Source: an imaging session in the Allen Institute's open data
# Gratings change which cells fire in layer 2/3 of a running mouse, and the swap differs with depth

A high-contrast drifting grating is the standard way to excite visual cortex. In this mouse it added little on average. Excitatory cells in layer 2/3 were only 16% more active during gratings than during the grey pauses between them. Beneath that nearly flat total, one set of cells switched on and another switched off.

The exchange differed with depth. At three of the four places imaged, coarse stripes moving fast almost silenced the cells about 245 µm down, but only partly suppressed those 100 µm above them. The shallow cells had a weak spot of their own, at stripes of middling width, and it appeared at all four places.

## The circuit and the experiment

Layer 2/3 of primary visual cortex combines input from layer 4 and the thalamus with feedback from other areas and with signals about movement. Its pyramidal cells pass the result to higher visual areas, under strong control from local inhibitory neurons. In this 114-day-old female, excitatory cells of the Cux2 line carried the calcium indicator GCaMP6f. Inhibitory cells were unlabelled, so everything said about them below is inference.

A two-photon microscope followed 818 cell bodies for 68 minutes, at 9.5 frames per second. They lay at four sites, each 400 µm across and each imaged at two depths. There were 473 shallow cells at 138–150 µm and 345 deep cells at 242–250 µm. "Deep" here means deeper within layer 2/3. The sites looked at different parts of the screen, up to about 55° apart.

The mouse was head-fixed on a running disc and had no task. It first saw ten minutes of small grating patches flashed at 81 positions. Then came 100 wide gratings at 80% contrast, each shown 15 times for one second, with 1.25 seconds of blank screen between them. They combined four angles (each drifting one way only), five spatial frequencies (from coarse, 0.02 cycles per degree, to fine, 0.32) and five temporal frequencies (1 to 15 Hz). The record gives neither exact stimulus sizes nor the brightness of the blank, which I take to be mid-grey. The mouse ran during 83% of the gratings, typically at 45 cm/s.

"Firing" below means calcium transients, sharp rises that stand clear of noise and of the glow from surrounding axons and dendrites (the neuropil). They probably mark bursts and miss most single spikes. A typical isolated transient raised fluorescence by about 90% and fell by half in 0.3 seconds. The median cell produced one every two minutes, and the busiest tenth of the cells produced 45% of them all.

## One group of cells replaces another

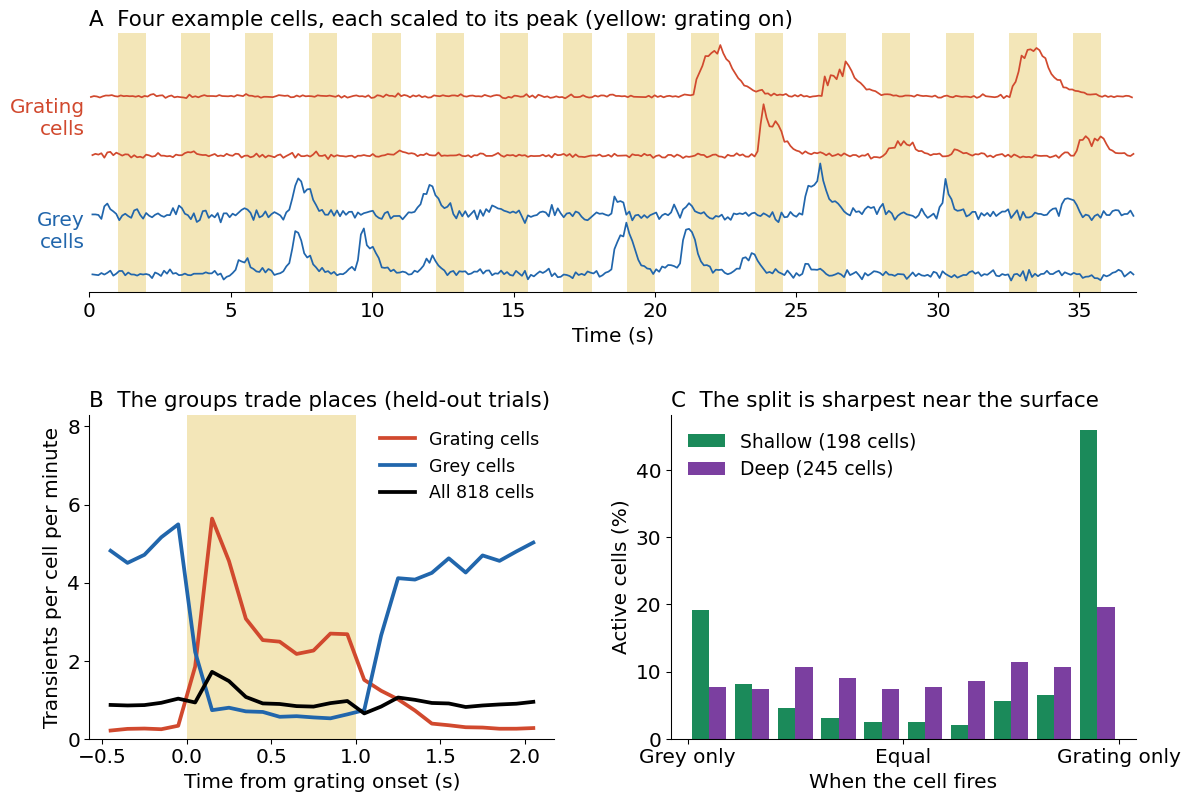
The average cell produced 1.04 transients per minute during gratings and 0.89 during grey. The balance was not fixed. Firing ranged from 0.8 to 1.9 times the grey level across sites, and gratings raised it by about a quarter during running but lowered it by about as much at rest.

Of the 443 cells active enough to judge, 217 fired reliably more during gratings and 133 fired reliably more during grey. I will call them grating cells and grey cells, though some grey cells might answer a drift direction that was never shown.

The differences were large. When cells were sorted on half the trials and measured on the rest, grating cells rose from 0.3 to 3.0 transients per minute. Grey cells fell from 4.8 to 0.7. They went quiet within about a tenth of a second of the grating's arrival and resumed about 0.2 seconds after it left. Apart from a brief excess at onset, the two changes nearly cancelled. Grey cells made up only 16% of all cells, yet they supplied 74% of the transients late in each pause. Most "spontaneous" activity in this tissue therefore belonged to an identifiable minority.

Grey cells were not simply rebounding from the last grating. Through the blank final minute of the session they kept firing at 3.7 transients per minute, close to the group's 4.1 in the short pauses. Gratings suppressed them by about 85% whether the mouse ran or stood still. The suppression was also their own: uncorrected fluorescence fell in 88% of them, although the neuropil around most of them brightened. The two groups were intermingled, and nearest neighbours shared a group no more often than chance.

Other work suggests a mechanism. In the same Cux2 line, many layer 2/3 cells prefer low contrast. Inhibitory somatostatin cells prefer high contrast, and the VIP cells that restrain them prefer low contrast (Millman and colleagues, 2020). A strong grating probably tips that balance towards inhibition across the whole layer. Cells whose input matches the grating would break through, and cells sustained by background input would stop.

## The division is sharpest near the surface

Grey cells made up a similar share of active cells at the two depths, 31% of shallow and 29% of deep. What differed was how fully a cell took sides. Among active shallow cells, 80% fired at least four times as much in one condition as in the other. Among deep cells only 45% did, and the rest filled the middle of the range. The difference was clear at three sites, and the fourth had too few deep cells to tell. It held among cells with similar numbers of transients and similar signal quality.

Shallow cells were also quieter, with a median of 0.30 transients per minute against 0.75. Fewer of them distinguished among the gratings, 45% against 71% (84% against 97% counting small events, which carry some neuropil signal). Responsiveness is already known to rise with depth in mouse visual cortex (O'Herron and colleagues, 2020). Here, strongly one-sided cells were about a third of all cells at both depths, and the deep tier's extra active cells fired in both conditions. Shallow grating cells were the more dependable, answering their best grating on a median of 63% of trials, against 41% for deep ones.

My guess is that shallow cells sit further below threshold, so that only one dominant input can make them fire. Deep cells, nearer layer 4, may be pushed over threshold by several.

## Coarse, fast stripes shut down the deeper cells at three sites

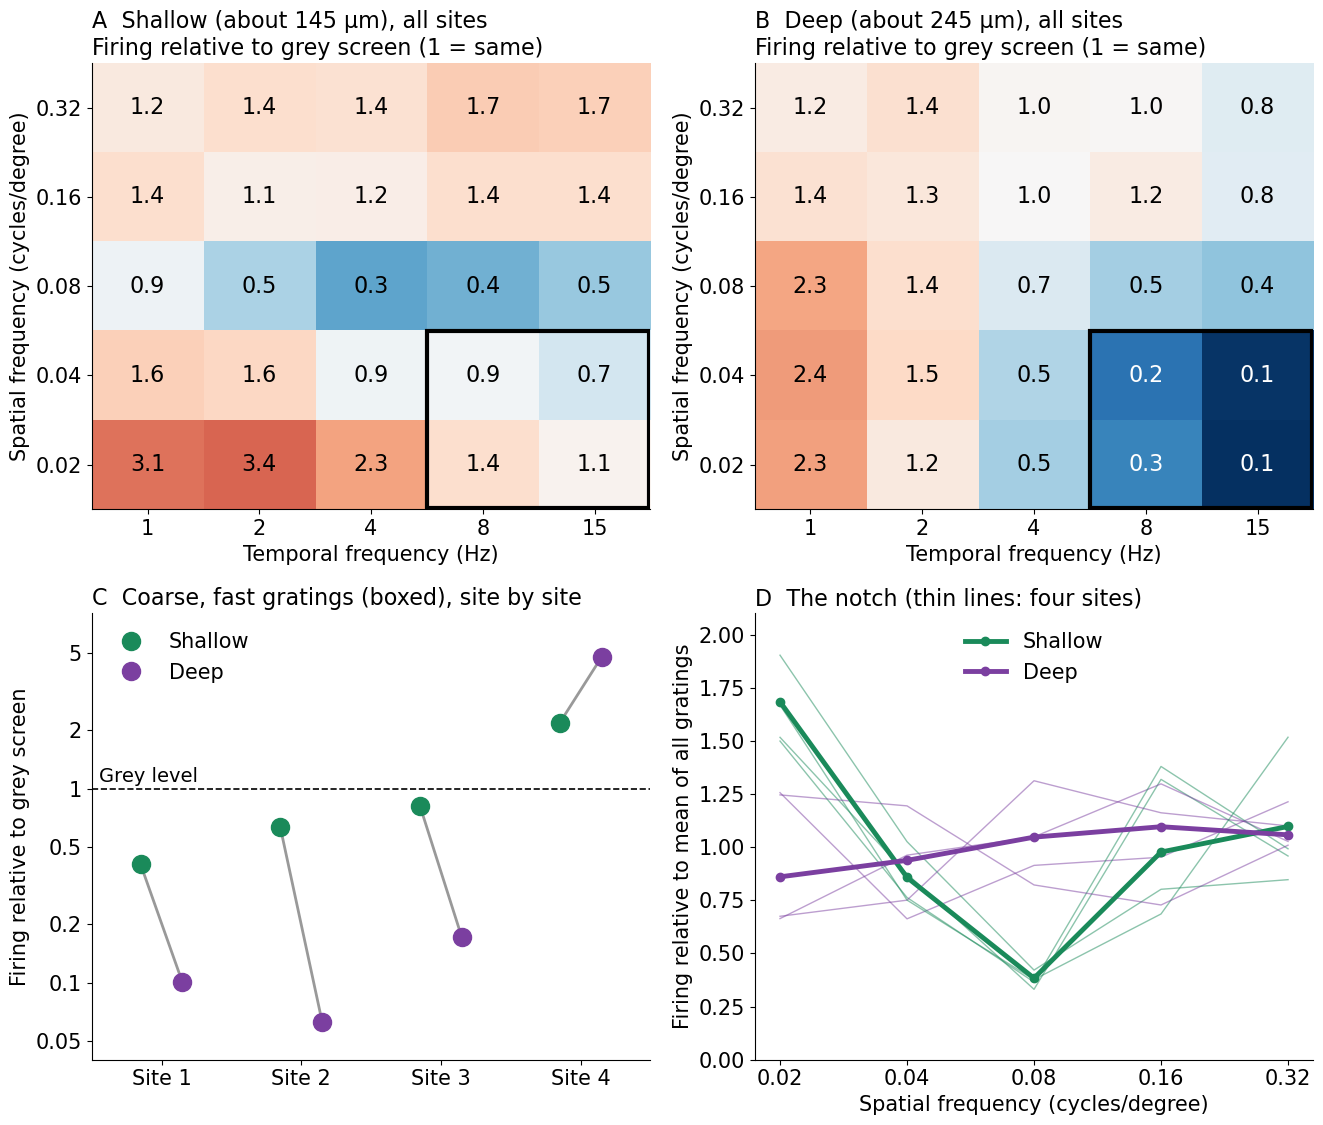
The near-constant total is an average over gratings that had very different effects. Coarse gratings (0.02 and 0.04 cycles per degree) drifting at 1–2 Hz nearly doubled deep firing. The same stripes at 8–15 Hz, sweeping past at 200 to 750 degrees per second, cut it from 1.08 to 0.18 transients per minute. That is 17% of the grey level, with a 95% interval across cells of 11–25%. The drop lasted the whole second and appeared in both still and running trials. A gentler measure that includes small events put deep activity at 34% of the grey level.

Two things combined to produce it. These gratings suppressed grey cells almost completely, to about 0.1 transients per minute at either depth. They also recruited almost no deep cells in exchange. Only 5 of 244 tuned deep cells had their best grating in this corner of the range.

The shallow tier had more replacements. There, 41 of 215 tuned cells preferred a coarse, fast grating, and just 14 cells supplied half of the firing. But about two-thirds of these specialists lay at a single site, and that site alone kept the pooled shallow total near the grey level.

Place therefore mattered as well as depth (panel C). At three sites, deep firing fell to 6–17% of the grey level and the deep neuropil dimmed. Shallow firing fell there too, but only to about 40–80%. At the fourth site, the one rich in specialists, both tiers were excited. Shallow firing doubled, and the mere 20 deep cells found there rose nearly fivefold, mostly because of three cells.

The shallow tier kept more information about these gratings. From 345 shallow cells they could be named correctly on 92% of trials, against 55% from as many deep cells. Without the fourth site the figures were 68% and 41%.

Activity that falls far below baseline shows that fast stripes affect the circuit, even where few cells are excited by them. Probably inhibition follows rapid, coarse modulation better than the excitation of deep cells does. A loss of steady drive from below would look the same. The specialists may have a separate supply, perhaps thalamic or feedback axons that favour the surface and certain parts of the map, but that is a guess.

## Shallow cells have a notch at middling stripe widths

A population usually responds best somewhere in the middle of its range. The shallow cells responded worst there. From the coarsest to the finest stripes, they produced 1.64, 0.86, 0.40, 0.97 and 1.08 transients per minute. At 0.08 cycles per degree they fired about half as much as they did to a blank screen.

All four shallow planes had their minimum at that frequency. The notch appeared in both halves of the session, in still trials and during steady running, and it remained when grey cells were left out. Only 7% of tuned shallow cells preferred this frequency, against 23% of tuned deep cells. Pooled deep firing was nearly flat across stripe widths, at 0.93 to 1.20 transients per minute, because the effects of slow and fast drift cancelled. The neuropil showed the notch at only some sites.

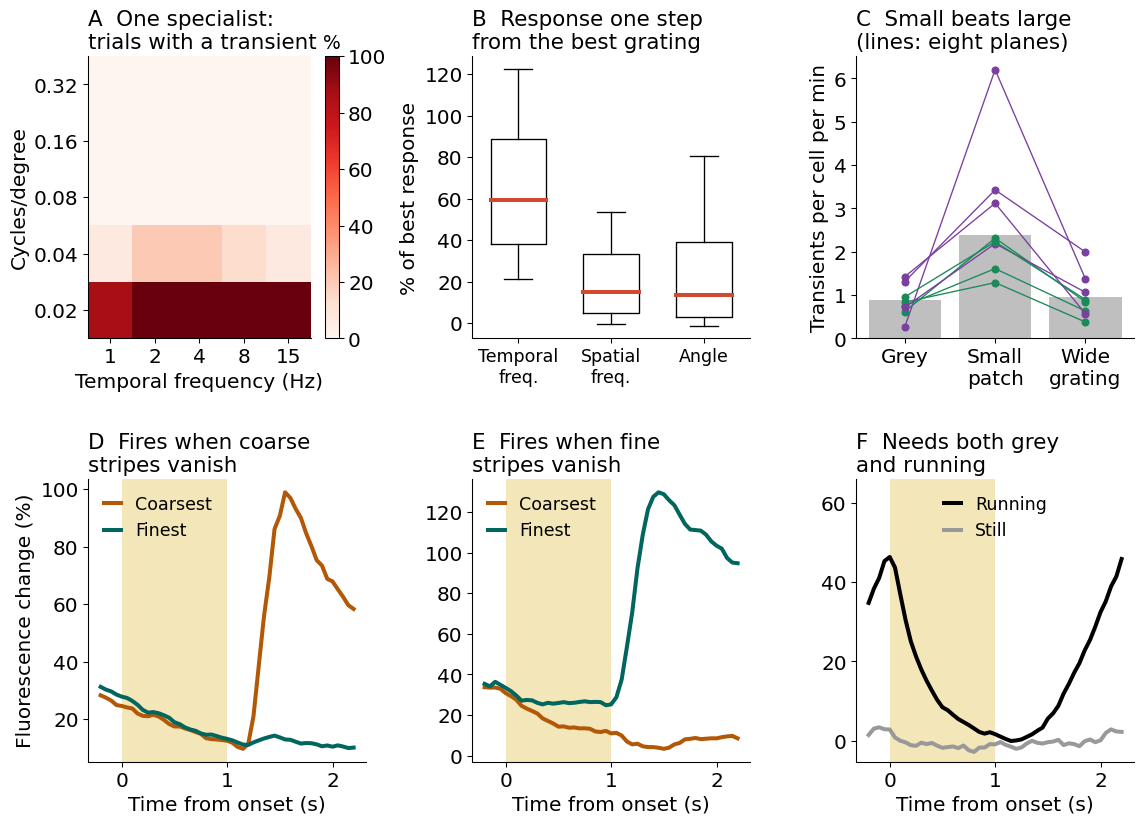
Shallow cells were not blind to these stripes. The small mapping patches had exactly this spatial frequency and drifted at 4 Hz. Over the first 0.3 seconds, a patch on a site's part of the screen raised shallow firing to 1.9 transients per minute, while the matching wide grating gave 0.7. Across all cells the figures were 2.4 for the patch, 1.0 for the wide grating and 0.9 for grey. The patch won in all eight planes (panel C; green shallow, purple deep), and also when only running trials were compared. Patches and wide gratings came in separate blocks with different timing, so this is not a pure test of size.

The patch's advantage fits surround suppression, in which somatostatin cells pool activity over a wide area and inhibit layer 2/3 pyramidal cells (Adesnik and colleagues, 2012). I suspect that the notch marks the stripe width that recruits the surround best, so that shallow cells escape mainly at the coarse and fine extremes. This cannot be the whole explanation, because deep cells also preferred the patch and had no such notch. Nor were patches shown at any other stripe width.

## Single cells are strict about stripe width and tolerant of tempo

Doubling or halving the temporal frequency of a grating cell's best stimulus left a median of 60% of its response (panel B above). Doubling or halving the spatial frequency left only 15%. That was as damaging as turning the grating by 45°, which left 14%. These values come from trials not used to pick the best grating, and the pattern was similar at both depths.

The typical grating cell exceeded half its peak response for just 3 of the 100 gratings. The typical grating drew a transient from 11 of the 818 cells. One shallow cell (panel A) fired on 73 of 75 presentations of the coarsest stripes at one angle, across a fifteenfold range of drift rates. It was virtually silent through the 900 trials with the three finest stripe widths.

Calcium signals exaggerate selectivity because they favour bursts, so tuning in spikes is probably broader. The same distortion applies to temporal frequency, however, and cannot by itself create the asymmetry. A plausible cause is that stripe width and angle must both fit the layout of a cell's inputs, and under heavy inhibition only a close fit reaches threshold. Drift rate changes the timing of those inputs but leaves the fit intact.

## A few cells report what has just disappeared

Seventeen cells, 13 of them shallow, fired at least three times as much just after a grating ended as during it or later in the pause. The strongest were selective for what had vanished. One shallow cell fired after 43% of the coarsest gratings and 2% of the finest (panel D). A deep cell did the reverse, firing after 53% of the finest and none of the coarsest (panel E). Neither fired much while the stripes were present. Release from tuned inhibition could explain this, as could input from cells that respond to an afterimage. Changes in the light reaching the retina may also contribute, since the pupil's area shrank by 11% for the finest stripes and hardly at all for the coarsest.

Another shallow cell needed two conditions at once (panel F). On a grey screen it produced 25 transients per minute while the mouse ran and 0.6 while it stood still. It fired during only one of the 1,500 gratings. Running without visual motion is what a "mismatch" cell, one that signals missing visual flow, should respond to. The screen was never coupled to the wheel, though, and similar signals can arise from ordinary visual tuning boosted by running (Muzzu and Saleem, 2021).

The mismatch reading does not fit grey cells as a group. Running reliably increased the activity of 26% of them and reduced that of 18%, and their average rate changed little.

## Fifty grating cells name the grating half the time, and running helps

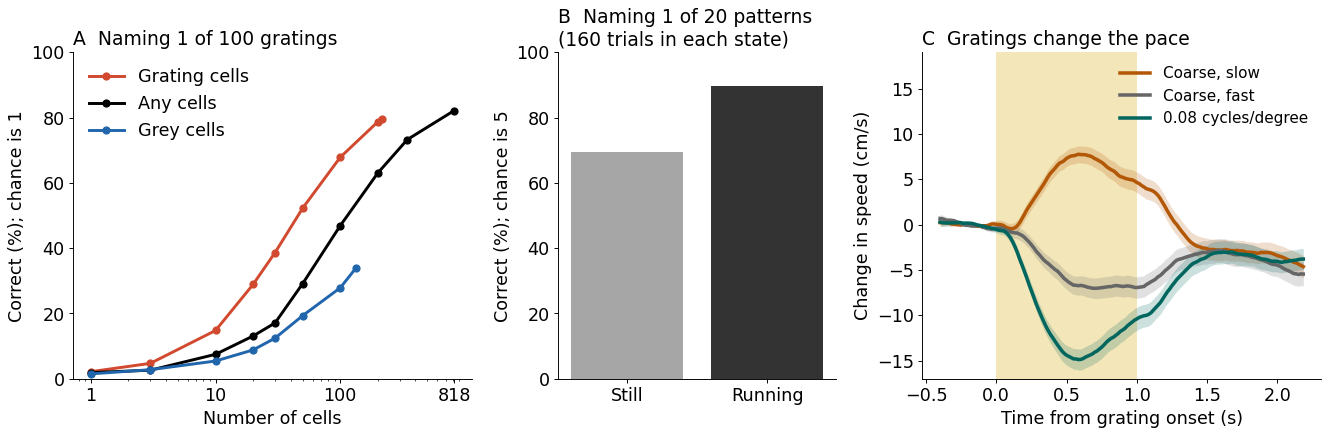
Sparse as it was, the activity was highly informative. A linear readout of all cells, using small events as well as large ones, named the exact grating out of 100 on 82% of held-out trials. Chance is 1%. It got stripe width and angle right 97% of the time each, and temporal frequency 84% of the time, as the single-cell tuning predicts. With the neuropil fully subtracted, overall accuracy was 74%.

A hundred randomly chosen cells reached 47%, and 50 grating cells reached 52%. The 133 grey cells together reached 34% (19% with the neuropil fully subtracted), so even the suppressed group carried information about the stimulus.

Running mainly strengthened the grating side of the exchange. Grating cells answered their favoured stimuli on 51% of running trials and 27% of still ones. The 100-way readout, trained mostly on running trials, scored only 35% at rest. Trained separately on 160 trials in each state, a readout identified the 20 combinations of width and angle 90% of the time during running and 69% at rest. This agrees with a larger survey that attributed better coding during locomotion to more reliable single cells (Christensen and Pillow, 2022). The pupil was smaller at rest and the gaze shifted, so arousal and eye position may share the credit. The same signals also reported the state itself. A hundred cells ranked a running trial above a still one 89% of the time, and the whole population did so 99% of the time.

The gratings in turn changed the running. From about 49 cm/s, the mouse sped up by an average of 6 cm/s for coarse, slow stripes and braked by 12 cm/s for stripes at 0.08 cycles per degree. Stripes at 0.16 slowed it almost as much, and the braking was strongest early in the session. The low firing of shallow cells at the notch thus does not mean that the stimulus went unseen. The measured movements cannot account for the cortical code, because speed, pupil and gaze together identified only 4% of gratings.

## What this session supports

In this one mouse, layer 2/3 reported a wide grating mainly by changing which cells were active. Suppression was a large part of the response, and two tiers only 100 µm apart were weakest for different stimuli. The exchange of groups and the shallow notch were the most consistent results. The deep shutdown held at three sites of four, and most shallow specialists for coarse, fast stripes lay at the remaining one.

The mechanisms remain untested. If surround inhibition carves the notch, shrinking the gratings or silencing somatostatin cells should fill it in. If the shallow specialists have their own supply, their answers to coarse, fast stripes should survive the silencing of layer 4.

